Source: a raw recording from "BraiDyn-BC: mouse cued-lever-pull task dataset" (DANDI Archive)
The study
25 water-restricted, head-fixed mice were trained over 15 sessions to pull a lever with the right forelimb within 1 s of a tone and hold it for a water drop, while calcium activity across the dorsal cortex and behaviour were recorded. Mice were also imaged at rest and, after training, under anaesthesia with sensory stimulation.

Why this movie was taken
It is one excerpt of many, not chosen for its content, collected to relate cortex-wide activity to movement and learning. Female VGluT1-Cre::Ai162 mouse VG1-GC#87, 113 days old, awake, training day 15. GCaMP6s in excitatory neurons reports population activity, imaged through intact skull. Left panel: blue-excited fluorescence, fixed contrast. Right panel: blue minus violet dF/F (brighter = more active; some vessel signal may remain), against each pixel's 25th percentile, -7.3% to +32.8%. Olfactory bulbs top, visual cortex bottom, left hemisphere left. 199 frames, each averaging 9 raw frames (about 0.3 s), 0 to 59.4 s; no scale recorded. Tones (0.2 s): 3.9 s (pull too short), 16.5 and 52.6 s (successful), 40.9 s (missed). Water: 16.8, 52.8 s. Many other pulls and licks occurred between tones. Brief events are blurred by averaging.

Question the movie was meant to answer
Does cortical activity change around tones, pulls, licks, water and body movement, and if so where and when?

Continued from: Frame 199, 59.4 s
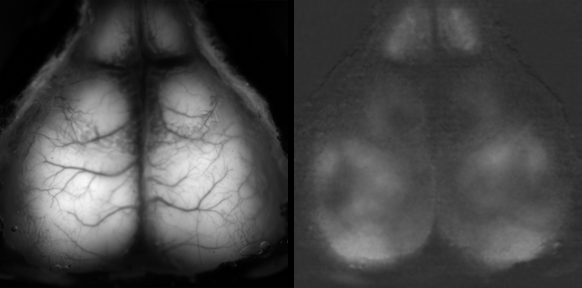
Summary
In this awake mouse, excitatory populations in both hemispheres activate in bouts, nearly all around logged pulling and licking. Anterolateral and medial frontal areas usually rise first, often with retrosplenial and lateral somatosensory cortex, while central limb cortex lags (12.3, 34.2, 51.9, 58.2 s). Much of the cortex joins as the mouse acts (12.9, 25.2, 44.1, 58.5 s), frontal activity fades, and limb-trunk, lateral and visual areas take over (30.0, 35.4, 54.0, 59.4 s). This order fits preparation or arousal followed by limb, face and visual feedback. Some limb episodes occur with no pull or lick (0.0, 15.0 to 15.6, 39.6 s). The longest episode follows the first reward, to about 21 s, with the strongest body movement of the clip. Bouts end in dips below reference, the 25th percentile, so these mean relatively quiet. The olfactory bulbs usually peak 1 to 2 s after licking or pulling starts, perhaps through sniffing.

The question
Yes for movement; only tentatively for tone and water. Over 2 s bins, limb somatosensory activity follows body load closely (rank correlation 0.73 to 0.90), as do lateral and visual cortex (about 0.8), but anterolateral frontal activity does so weakly (0.3). A strong limb-load relation also appeared in three of four other task recordings examined, including one of this mouse, but not in its day 10 recording. Left limb sites exceed the right slightly more during pulls than otherwise, by about 2 percentage points, as right-forelimb feedback predicts; the clearest case is 4.3 to 5.3 s. Frontal cortex rises before several bouts: 1.9 s before licking at 4.0 s, about 0.7 s before 12.7 s, 0.5 to 1.3 s before 25.0, 29.3, 34.8 and 43.8 s, and 2.3 s before 52.7 s. It shows no resolved lead at 7.5, 37.0, 47.6 or 58.2 s, and barely responds at 31.2 s. Around the missed tone, a brief frontal and left lateral response appears at 40.8 to 41.1 s without a pull. At the other tones, pre-existing frontal activity or movement in the same frame prevents separation, and water coincides with pulls or licks. Four tones are too few for a firm cue effect, and correlation does not show cause.

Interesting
1. From 50.4 to 52.5 s frontal cortex climbs strongly before the tone, with body load at its lowest and no pull or lick. It may mark anticipation or preparation; pre-movement activity predicts self-initiated pulls in other mice (PMC9671502). The timing is clear, the meaning is not. Aligning many tones and pulls to video, then silencing frontal cortex, would test this.

2. Right limb cortex exceeds the left mainly when no pull is logged (37.8 to 42.9 s), so the trained right forelimb cannot explain it. Left-limb or postural movement is likely; uneven optical access could contribute. Tracking all four limbs and mapping each by touch would test this.

3. The sagittal sinus flares as many pull and lick bouts begin (4.2, 17.7, 44.1, 53.1, 58.5 s), and lick-aligned sinus brightening occurred in all five task recordings examined, three of this mouse and two of others. No sideways image shift accompanies it, so venous blood change or movement out of focus is likely. It warns that part of each broad onset may not be neuronal. GCaMP-negative mice and direct vessel imaging would test this.

